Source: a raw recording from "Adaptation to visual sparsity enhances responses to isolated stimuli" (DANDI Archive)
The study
The authors image genetically targeted neurons of the motion-vision pathways in the optic lobe of living, head-fixed Drosophila by two-photon microscopy while the fly views light and dark patterns. They ask how these neurons adapt to stimulus sparsity, that is, whether contrast changes are rare and isolated or dense.

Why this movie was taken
It is one of many recordings, covering several ON- and OFF-pathway cell types. Here Mi1 neurons (ON-pathway medulla cells) express GCaMP6f (brighter = more calcium; genotype listed as +;UASGC6f;R19F01) in a female 2-7 days old. One plane, 930 nm excitation. Top: fluorescence, background-subtracted, fixed contrast. Bottom: change from each pixel's median in the clip (grey none, white brighter, black dimmer). First minute (0-59.69 s) of a 6 min recording; 195 frames, each averaging 4 raw frames, about 0.31 s apart at the stated 13 frames/s (the file also carries a conflicting rate of 3). Smoothed and enlarged 2x; no motion or bleaching correction beyond the authors' alignment. Scale and orientation are not recorded, nor which stimuli were given or when. Speckle is photon noise; paired black and white edges may be tissue motion; faint stripes may be stray stimulus light. The clip was not chosen for its content and may be uneventful.

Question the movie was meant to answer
How does calcium in Mi1 neurons change, where and when, while the fly views visual stimuli, and does this depend on stimulus sparsity?

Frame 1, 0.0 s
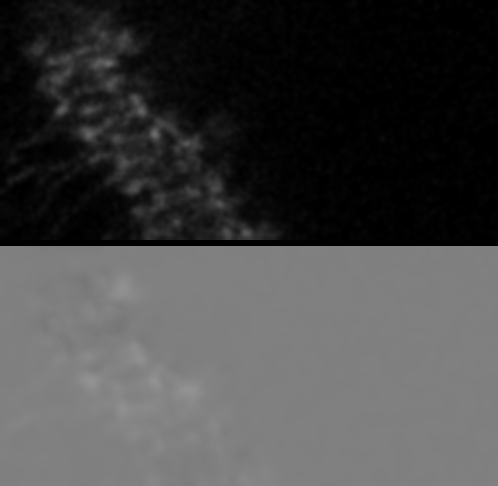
The band crossing the field is a slice of the fly's medulla filled with the neurites of Mi1 neurons, about one per retinotopic column, each sampling a small patch of visual space. From other work, when light rises photoreceptors inhibit L1 with histamine, so L1 hyperpolarizes and releases less glutamate; Mi1, which that glutamate inhibits, then depolarizes and admits calcium, with GABA pathways also contributing [PMC6845231]. Mi1 arborizes mainly in layers M1, M5 and M9/10, and its cholinergic output probably excites the T4 motion detectors [PMC5435463]. The bright knots along both margins and within the band are probably these arbors, joined by faint crossing neurites. The thin fibres leaving one side may be neurites running to cell bodies in the cortex, but layer identity and orientation are uncertain.

GCaMP6f reports calcium in these arbors, and the experiment asks whether the response to a contrast change depends on how isolated it is from others.

The terminals now carry modest, uneven calcium. Knots at both margins of the middle stretch, plus one toward the upper end, sit slightly above their clip median, while much of the rest is near it. A local light response, spontaneous activity or a small tissue shift could each explain this; a single frame with unknown stimulus timing cannot distinguish them.

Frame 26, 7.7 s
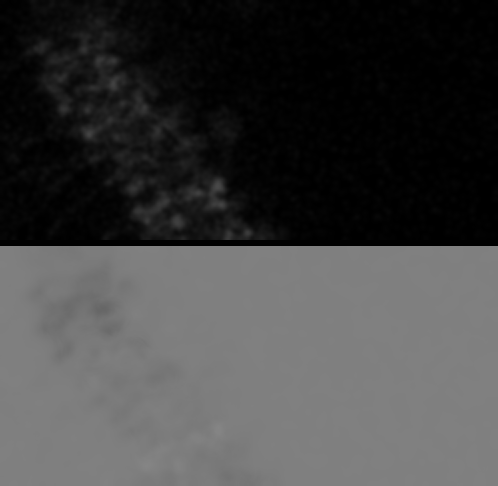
The Mi1 neurons fell quiet, then fired two shared calcium rises, the second of which has just ended. Calcium in their arbors sank to about half its clip median by 2 s. It then jumped to about twice the median at 4.3 to 4.6 s, highest from the upper-middle columns to the lower end and weak in the upper columns. It was below median again by 5.2 s, and a second surge of the same size peaked at 6.5 s, strongest toward the lower end. The knots brightened where they lay and the thin fibres rose with them, so lateral tissue movement cannot explain the surges.

Each rise began within about 0.3 s of a faint, even light appearing outside the tissue, from about 4.1 to 5.2 s and again from 6.1 to 7.2 s. This is probably stray stimulus light, and its abrupt on and off differ from the slower decay of the calcium signal. A wide light increase that releases Mi1 from L1's inhibition therefore fits best. Calcium fell close to each light's end, though the first response was already dropping by 4.9 s, as expected of a partly transient ON response.

Now the whole band is below median, deepest in the upper columns and least in the lower ones. These two rises say nothing yet about sparsity.

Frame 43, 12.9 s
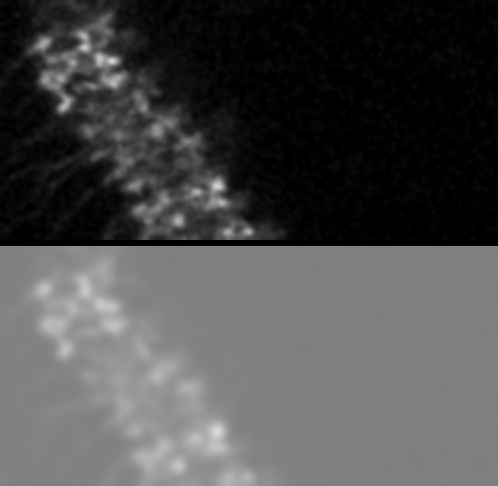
The Mi1 population is firing shared calcium rises in step with repeated light. After the surge at 6.5 s, arbors along the band were raised again at 8.6 s, from 10.5 to 11.1 s, and from 12.6 to 12.9 s, falling to 40 to 50% below their clip median at 9.8 and 12.0 s. Faint light outside the tissue switched on for about a second with each rise and off in each trough, a cycle of about 2 s. It is probably stray stimulus light, far too weak to account for the band's own change, so each light increase probably releases Mi1 from L1's inhibition and each decrease restores it.

The columns do not share each rise equally. Lower and middle arbors dominated the earlier ones. In this latest one the lower arbors peaked at 12.6 s, and about 0.3 s later knots on both margins of the upper end jumped to their highest level so far, about 130% above median. Relative to their own baselines, the upper columns now match the middle stretch. The light on their visual patch may have differed, or their gain may have risen, since the stray light does not show the pattern. The lower arbors show no decline across repeats, but without a sparse comparison this cannot test adaptation to sparsity.

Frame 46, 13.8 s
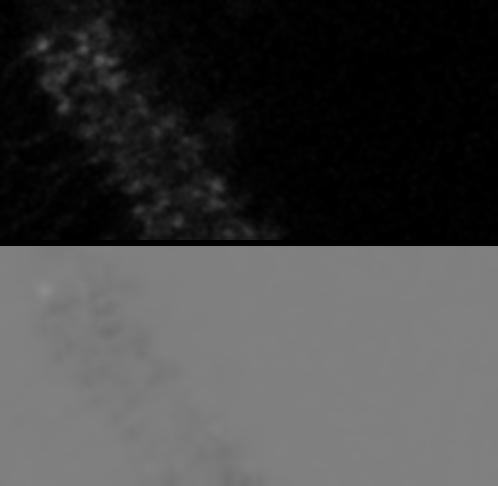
The Mi1 neurons are shutting off their shared response and clearing calcium from the arbors. The upper columns held their peak through 13.2 s while the lower ones had already begun to fade. The whole band then fell steeply, reaching about a third below its clip median by 13.8 s. Arbors and thin fibres dimmed together while the knots kept their places, so this is a calcium fall rather than sideways tissue movement.

Most of the drop took about 0.6 s, fast enough that calcium entry probably stopped abruptly around 13.2 s, leaving clearance and GCaMP6f decay. The faint light outside the tissue went off at about that moment, so a light decrease is the best explanation: L1 would depolarize and its glutamate would again inhibit Mi1 through chloride channels, as known from other work. A transient ON response running out under steady light is less likely here. The undershoot does not prove active inhibition, since the median includes many responses. One knot at the upper margin stays faintly raised, perhaps from slower clearance.

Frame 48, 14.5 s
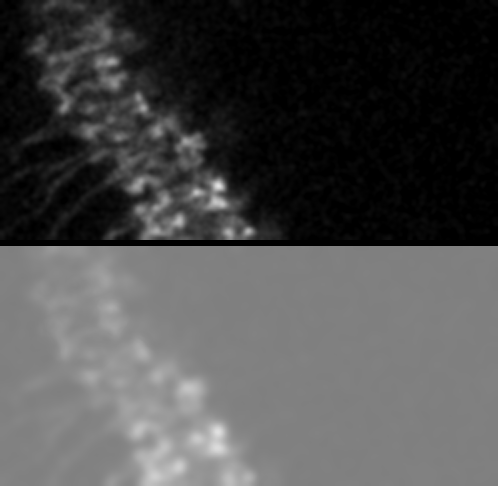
The Mi1 neurons have launched another shared calcium rise within 0.6 s of the trough, with the lower columns slightly ahead. At 14.2 s, as the faint light outside the tissue came back on, arbors in the lower and lower-middle stretch were already above their clip median while the upper ones stayed at or below it. By 14.5 s the whole band was raised, with both margins of the lower end highest. The thin fibres rose fastest and were already near their peak, so calcium is probably rising through much of each neuron, although a small focus shift could add to their sharpness.

Renewed release from L1's inhibition would explain this rise. The lower columns have been a little ahead at each onset so far, usually by about a tenth of a second and by up to 0.3 s in the previous cycle. With the light coming on for the whole field at once, this looks more like a steady difference between columns, in input or gain, than a stimulus sweeping across them. A larger response crossing the median sooner would give the same impression. The lower arbors' strong response so soon after the last one shows no obvious fatigue, but the stimulus contrast is unknown.

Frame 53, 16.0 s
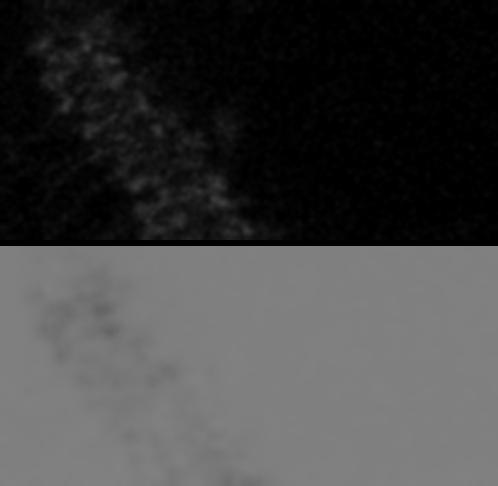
The Mi1 neurons held calcium high for about 0.6 s, then shut the response down across the whole band. The lower arbors peaked at 14.8 s and were easing by 15.1 s, while the uppermost columns kept their peak to about 15.1 s. This small lag resembles the one in the previous cycle, so those columns probably respond a little later or are driven differently.

The fall was shared: nearly all arbors and the thin fibres dropped steeply after 15.1 s, the middle and upper-middle stretch nearing its median slightly before the two ends. The faint light outside the tissue went off at about 15.3 s. A widespread light decrease restoring L1's glutamatergic inhibition is therefore more likely than each column's transient simply running out.

By 16.0 s most of the band sits below its median, most clearly in the upper columns. Stronger inhibition there is possible, but a higher resting signal would also deepen their dip.

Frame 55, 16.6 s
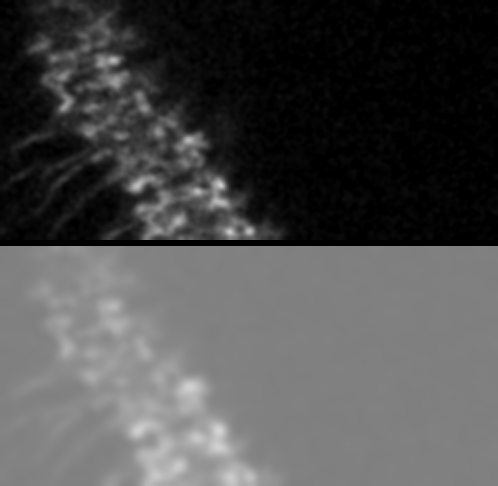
The Mi1 neurons have started another shared calcium rise, coming straight out of the trough as the faint light outside the tissue returned at about 16.2 s. Most of the increase appeared by 16.3 s, when arbors in nearly every column had passed their clip median. By 16.6 s they had climbed further, again highest in the lower stretch. This onset comes about 2 s after the last one and fits a repeating light increase that frees Mi1 from L1's inhibition.

The upper columns rose alongside the lower ones but less far: at 16.3 s the lower columns had covered about 70% of their rise above median and the uppermost well under half. The small lag therefore remains, and unequal drive could explain part of it.

In the lower stretch, arbors on both margins rose together, each at about two thirds of its peak at 16.3 s, as expected if one input depolarizes the whole Mi1 cell. The fibres changed little after 16.3 s while the arbors kept rising, perhaps because calcium entry continues mainly in the arbors.

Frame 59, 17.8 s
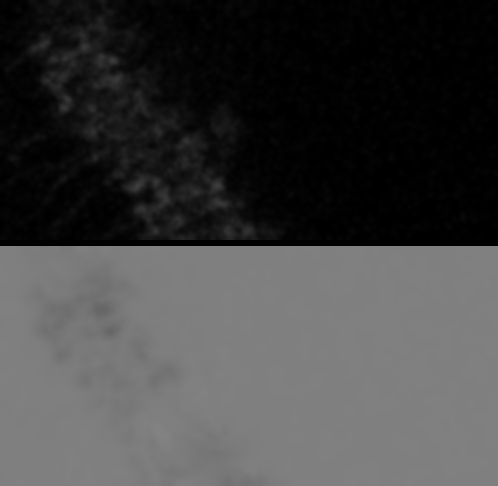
The Mi1 neurons have ended this response and cleared calcium from the whole band, completing another cycle of roughly 2 s. Calcium stayed near its peak through 16.9 s, then fell over about 0.9 s, with the thin fibres dimming alongside the arbors. The knots kept their places, so lateral movement does not account for the loss. The faint light outside the tissue went off at about 17.2 s, so calcium entry probably stopped when a light decrease restored L1's inhibition.

The topmost arbors held on best: they had barely fallen at 17.2 s, when the lower ones had already lost about a third of their rise. This repeats the order at 13.2 s. By 17.5 s only the lower columns stayed clearly raised, because they fell from a higher peak.

By 17.8 s the upper columns are again deepest below median, repeating the 16.0 s pattern. The lower arbors end nearer theirs, dipping slightly on both margins.

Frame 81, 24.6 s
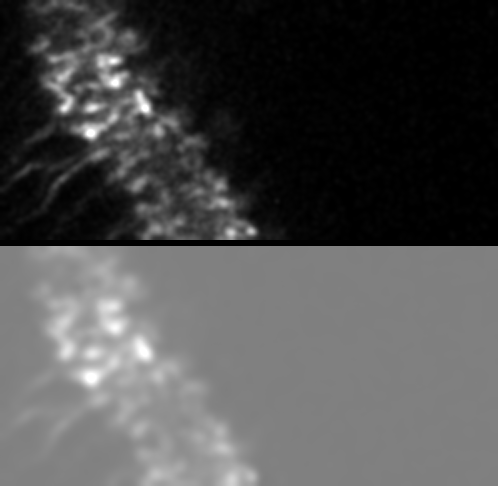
The Mi1 neurons broke off their 2 s rhythm, stayed quiet for several seconds, then launched a strong new calcium rise. The faint light pulses outside the tissue stopped after about 17.2 s, so the rhythm probably ended because the flashes did. Most arbors stayed below their clip median from 17.8 to 22.5 s, with L1 presumably still inhibiting Mi1. The tissue shifted slowly toward the fibre side after 19 s, so the small patch that brightened at the lowest tip around 21 s may be movement.

Activity returned from the upper end: the topmost arbors stepped up at 21.2 s, though the shift may contribute, and clearly by 22.8 s, and the upper columns stayed raised at 23.4 s while the lower ones remained below median. By 24.6 s, with the tissue back in place, the strongest calcium lay in the upper-middle columns at about four times their median, and the rest of the band and the fibres were raised. This order suggests brightening that moved across the columns' visual patches, probably followed by a wider light increase. The response already exceeds any during the flashes, which fits recovery from adaptation, but stronger contrast or a better-matched pattern could also cause it.

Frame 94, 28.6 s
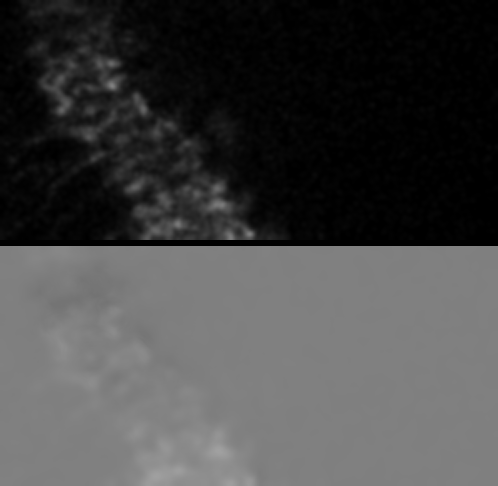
The Mi1 neurons carried the new response to every column, held calcium high for nearly 3 s, then shut down in a steady sweep from the upper end to the lower. The lower columns joined strongly by 25.2 s, after the upper-middle ones. The fibres peaked around 26.5 s, and the middle stretch climbed on to its peak at 27.4 s. This plateau far outlasts the responses to the flashes, and GCaMP6f decay alone is too fast to explain it. Sustained light, or closely spaced brightenings that the sensor blends, probably kept Mi1 released from L1's inhibition.

The lowest arbors eased around 26.2 s while those above stayed high, then rebounded to their strongest level at 27.7 s, so local input was still varying. By then the topmost columns had already lost most of their calcium. The half-fall point then travelled down the band in about 0.8 s, each column shutting off shortly after its upper neighbour. So orderly a sequence across retinotopic columns is best explained by a dark edge moving over their visual patches and restoring L1's inhibition in turn. By 28.6 s only the lower arbors were modestly raised. Sparsity adaptation remains untested.

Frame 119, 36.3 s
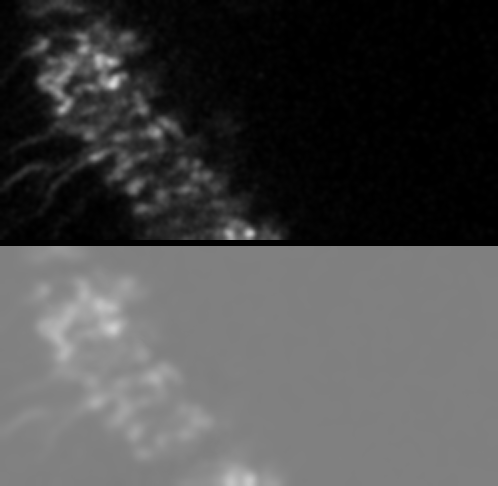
The Mi1 neurons went quiet across the whole band, then answered with a patchy, long-lasting calcium rise. By 29.8 s nearly all arbors were below their clip median and most stayed there at 31.1 s, as expected if L1 was again inhibiting them. From 32.0 to 32.6 s the lowest tip and some upper columns became active while the middle was still low, so this response did not begin as a single sweep from one end. The tissue lay slightly shifted toward the fibre side then, but both groups stayed active after it returned.

By 33.8 to 34.2 s knots on opposite margins of the upper band carried the most calcium in the band, joined by a faint beaded neurite. They eased by 35.1 s and surged together a second time at 35.4 s. They are probably outer and inner arbors of one or a few Mi1 columns, twice driven together by a local brightening. Those arbors had eased again by 36.3 s as calcium rose in the topmost columns above them, and the arbors just above the active tip returned near median. Changing local contrast fits best. The fibres outside the band rose from 34.8 s and were clearest around 35.7 s, just after the second surge, though focus could contribute.

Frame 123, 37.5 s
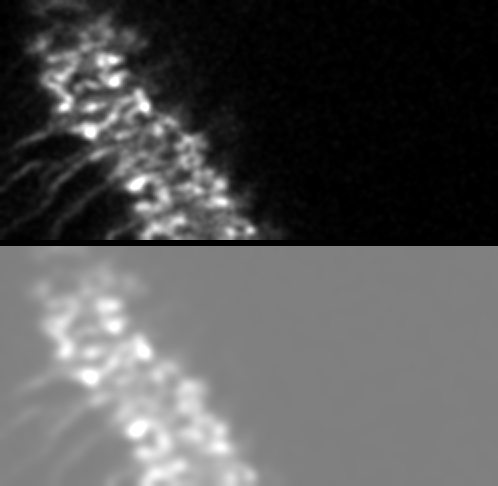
The Mi1 neurons have turned their patchy activity into a strong rise across almost the whole band. Calcium in the upper columns first eased slightly by 36.6 s. Middle and lower arbors then climbed from 36.9 s, with the largest increase by 37.2 s, and the upper columns strengthened most clearly at 37.5 s. A wide light increase that frees Mi1 from L1's inhibition would explain this, reaching the lower columns a little sooner or driving them harder.

Two groups did not follow: the topmost arbors stayed only modestly raised, and the lowest tip, already active, faded as its neighbours brightened. Those columns probably saw different local contrast, or the tip's response was already declining.

A beaded neurite now links bright knots on opposite margins of the upper-middle band, probably two arbors of one Mi1 cell. Fibres beside the lower columns appeared together with their arbors' rise, which weakens my earlier idea of delayed fibre calcium, though a focus shift may contribute.

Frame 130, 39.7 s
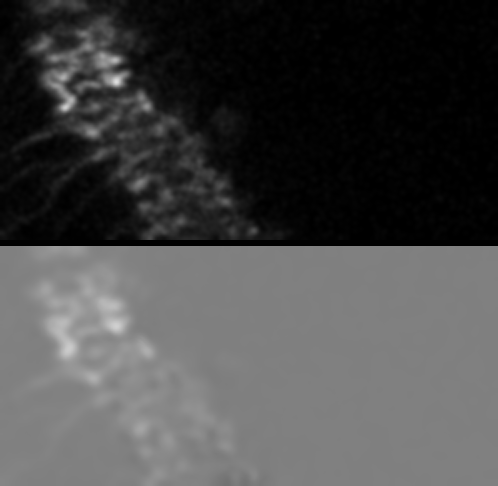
The Mi1 neurons held calcium high across most columns for about 1.5 s, then shut down in a steady sweep from the lower end to the upper. By 38.8 s the upper columns had dipped, with the topmost near their clip median, while middle and lower-middle arbors reached their highest level. The pattern then flipped: the upper columns rebounded at 39.1 to 39.4 s as the middle and lower ones began a steep fall, losing most of their rise by 39.7 s and leaving the lowest tip at about its median. The upper columns are now fading too, but remain clearly raised.

The half-fall point moved up the band in about 0.8 s, as expected if a dark edge crossed the columns' visual patches and restored L1's inhibition one after another. Opposite changes within one plane are hard to explain by a focus shift, so the upper dip and rebound were probably a brief local darkening then brightening. Upper knots on both margins dipped and recovered together, as expected if arbors of the same Mi1 cells share one input. The sweep runs opposite to the one at 28 s, at similar speed, so shutdown order is not a fixed property of the cells.

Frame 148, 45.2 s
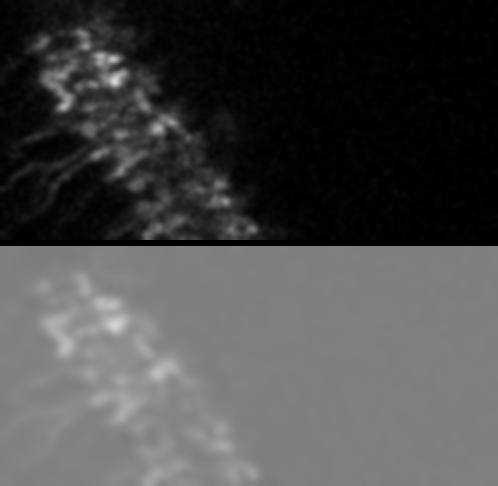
The Mi1 neurons finished the response, stayed quiet for about 3 s, then began a new calcium rise in the upper columns that spread along the band. The upper arbors lost their late activity by 40.6 s and stayed clearly below median. The lower ones, already below theirs, made a small, brief rise to about a quarter above it at 40.9 to 41.2 s before going quiet by 42.5 s, perhaps a weak local brightening. Renewed L1 inhibition in darkness would explain the quiet period, although steady light after a transient response is also possible.

Calcium returned patchily: by 44.3 to 44.6 s the topmost arbors and a strip crossing the upper band were raised, while knots between them stayed low. The strip may be one active column, but the tissue was slightly displaced then, so movement could contribute. By 45.2 s those knots and the middle arbors had risen strongly, the lower ones moderately, and the fibres with them, suggesting a wider light increase. The upper-first onset resembles that at 22.8 s, probably from similar pattern motion. The strong response shows no lasting fatigue, but cannot isolate an effect of sparsity.

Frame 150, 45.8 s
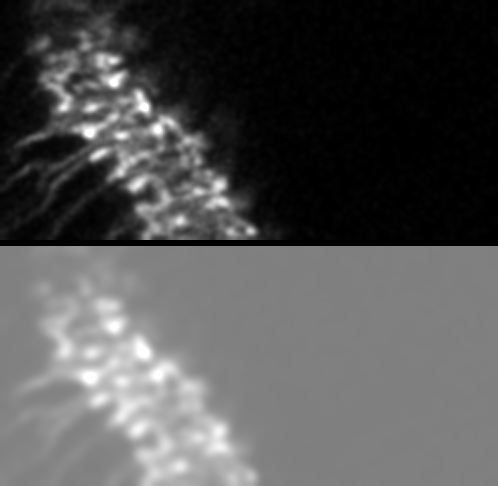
The Mi1 neurons have turned the upper-led response into strong activity along almost the whole band, with different columns peaking at different times. The largest jump came in the lower columns by 45.5 s, on both margins. By 45.8 s their lowest arbors had levelled off or eased slightly, while middle and upper-middle knots were still climbing to the highest calcium in the band, and the upper columns were climbing too. The lower columns thus overtook the upper ones that had started first, so this was not a simple spread from the upper end.

A wide light increase releasing Mi1 from L1's inhibition would explain the shared rise, with local contrast probably setting each column's timing. The topmost arbors stayed only modestly raised, so their patch probably brightened less or had not yet reached its peak. Arbors on both margins, crossing neurites and outside fibres strengthened together, as expected if depolarization admits calcium through much of each cell, though sharper focus may contribute by 45.8 s.

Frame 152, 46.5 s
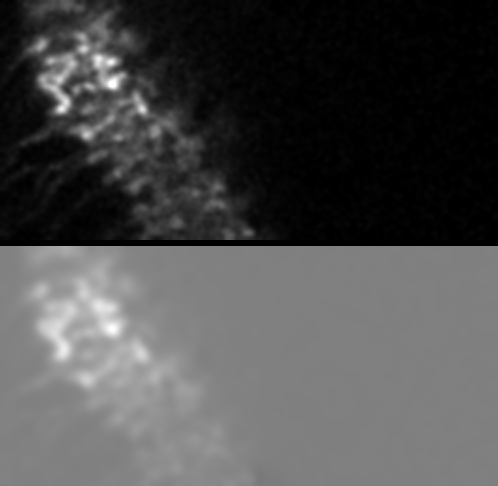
The Mi1 neurons are shutting down from the lower columns upward, while those near the upper end are still responding. By 46.2 s the lower arbors had already lost nearly half their calcium rise, just as upper knots on both margins climbed to their peak. The middle and upper-middle arbors then fell steeply, leaving the lower stretch modestly above its clip median at 46.5 s and the upper columns strongly raised, though most are beginning to ease.

This orderly sweep repeats the shutdown around 39 s and suggests that a darkening moved over the columns' visual patches, reaching the lower ones first. Simultaneous rise and fall within one plane argues against a focus shift as the main cause. Paired upper knots probably include arbors of the same Mi1 cells sharing one input.

The topmost arbors kept gaining calcium after 45.8 s, so their weak signal then partly reflected a later response, not simply less brightening. The outside fibres, which leave mainly beside the middle and lower columns, dimmed with those columns: they had lost more than a third of their signal by 46.2 s and most of the rest by 46.5 s.

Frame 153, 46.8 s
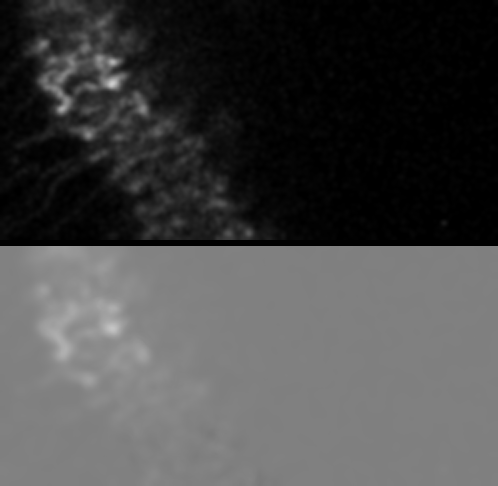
The shutdown has now reached the upper Mi1 columns, and calcium is falling there on both margins at once. In about 0.3 s their arbors lost more than half of their rise but remain clearly raised, while the middle arbors are about 50% above their clip median and the lower ones have settled near it. So fast a drop suggests that calcium entry has largely stopped and that clearance and GCaMP6f decay are shaping the fall. Darkening that reaches these columns last and restores L1's inhibition fits the sequence best.

The topmost arbors are dimming too, but they lost only about a third of their signal from a late peak at 46.5 s, probably because their visual patch changed last. In the upper columns, one knot on the margin away from the fibres stays highest, but it also started highest, so slower clearance there is not shown. The outside fibres have fallen to roughly half above their median and look finer, so they are losing calcium with the arbors, and a slight focus change may add to their clarity.

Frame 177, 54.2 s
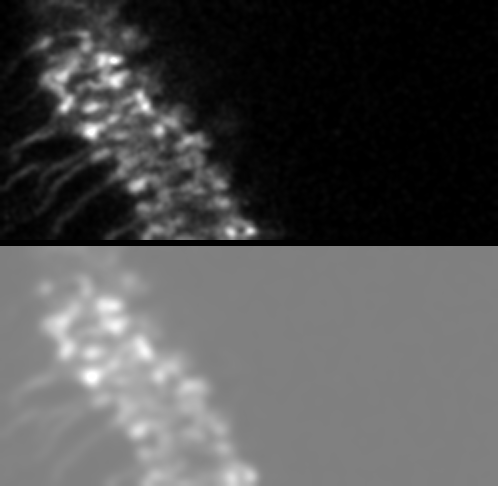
The Mi1 neurons went silent for several seconds, then fired a response that began in the upper columns and came to fill the band. All arbors were below their clip median by 48.0 s and stayed low at 49.2 s, as expected under renewed L1 inhibition. A faint lower brightening at 50.5 s came while the tissue was shifted sideways, so movement probably explains it.

At 51.4 to 51.7 s the upper columns became strongly active on both margins while their neighbours stayed below median. This sharp border fits retinotopic columns driven by a local brightening. Their calcium sagged by 52.6 s and then rose again, and from 52.9 s it spread to the upper-middle and middle columns before climbing steeply almost everywhere by 54.2 s. The lower columns rose last, so a brightening probably moved across the columns' visual patches and widened.

The fibre beside the topmost columns brightened with them at 51.4 s, and other fibres followed later with their own columns. This supports their being neurites of the same Mi1 cells. The upper columns' strong response also shows that they are fully responsive when their own patch is driven.

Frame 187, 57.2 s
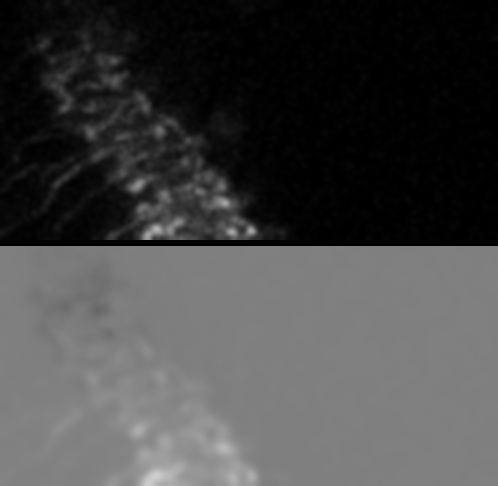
The Mi1 neurons ended one broad response and fired a second before calcium had fully cleared, and both the second rise and its shutdown swept from the upper columns toward the lower. The upper and lower columns were all high at 54.8 s. By 55.4 to 55.7 s most of the band had dropped to about twice its clip median, but the uppermost arbors were already rising again. The new rise was strongest in the upper columns at 56.0 s, in the middle at 56.3 s and at the lower end by 56.6 s, on both margins and with the outside fibres.

The shutdown followed the same path about 0.8 s behind, the upper columns falling by 56.6 s while the lowest were still at their peak. Each sweep crossed the band in about 0.7 to 0.8 s. A bright region followed by a dark edge, both moving across the columns' visual patches, would explain this: release from L1's inhibition, then its return, column by column. Such opposite changes in one plane are not a focus shift. By 57.2 s the topmost arbors were below median and only the lower ones clearly raised, as at 28.6 s.

The middle columns' second peak at least matched their first, so this pair shows no obvious fatigue, but unknown contrast leaves sparsity adaptation untested.

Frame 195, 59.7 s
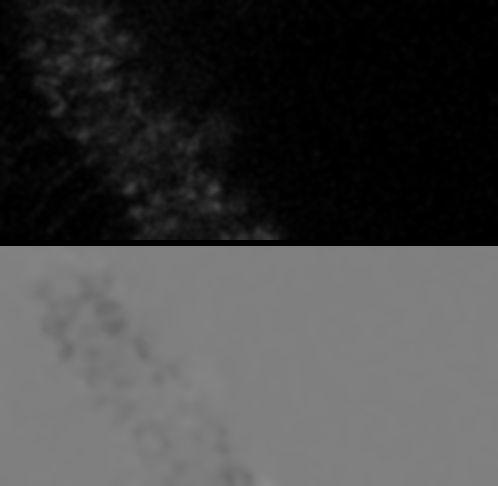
The Mi1 neurons finished their shutdown, stayed quiet for at least a second, and may now be starting a weak recovery. The lower columns lost most of their remaining calcium by 57.5 s, and by 58.2 s the whole band and its fibres were below median, deepest in the upper columns. Entry had probably stopped, leaving clearance and GCaMP6f decay to finish the fall, as expected if L1 was again inhibiting Mi1.

From 59.1 s the band brightens diffusely toward its median but stays about a third below it. Meanwhile the upper knots have shifted toward the fibre side and blurred, and the lowest tip shows a bright edge beside a dark one. Tissue or focus movement therefore explains at least part of this change; a small calcium rise is possible. Similar sideways shifts accompanied the quiet periods around 21 and 50 s.

Over this minute, Mi1 responded first to about seven evenly spaced light pulses and then in longer responses that swept across the columns in changing directions, without obvious lasting fatigue. Dependence on sparsity cannot be judged without the stimulus record.

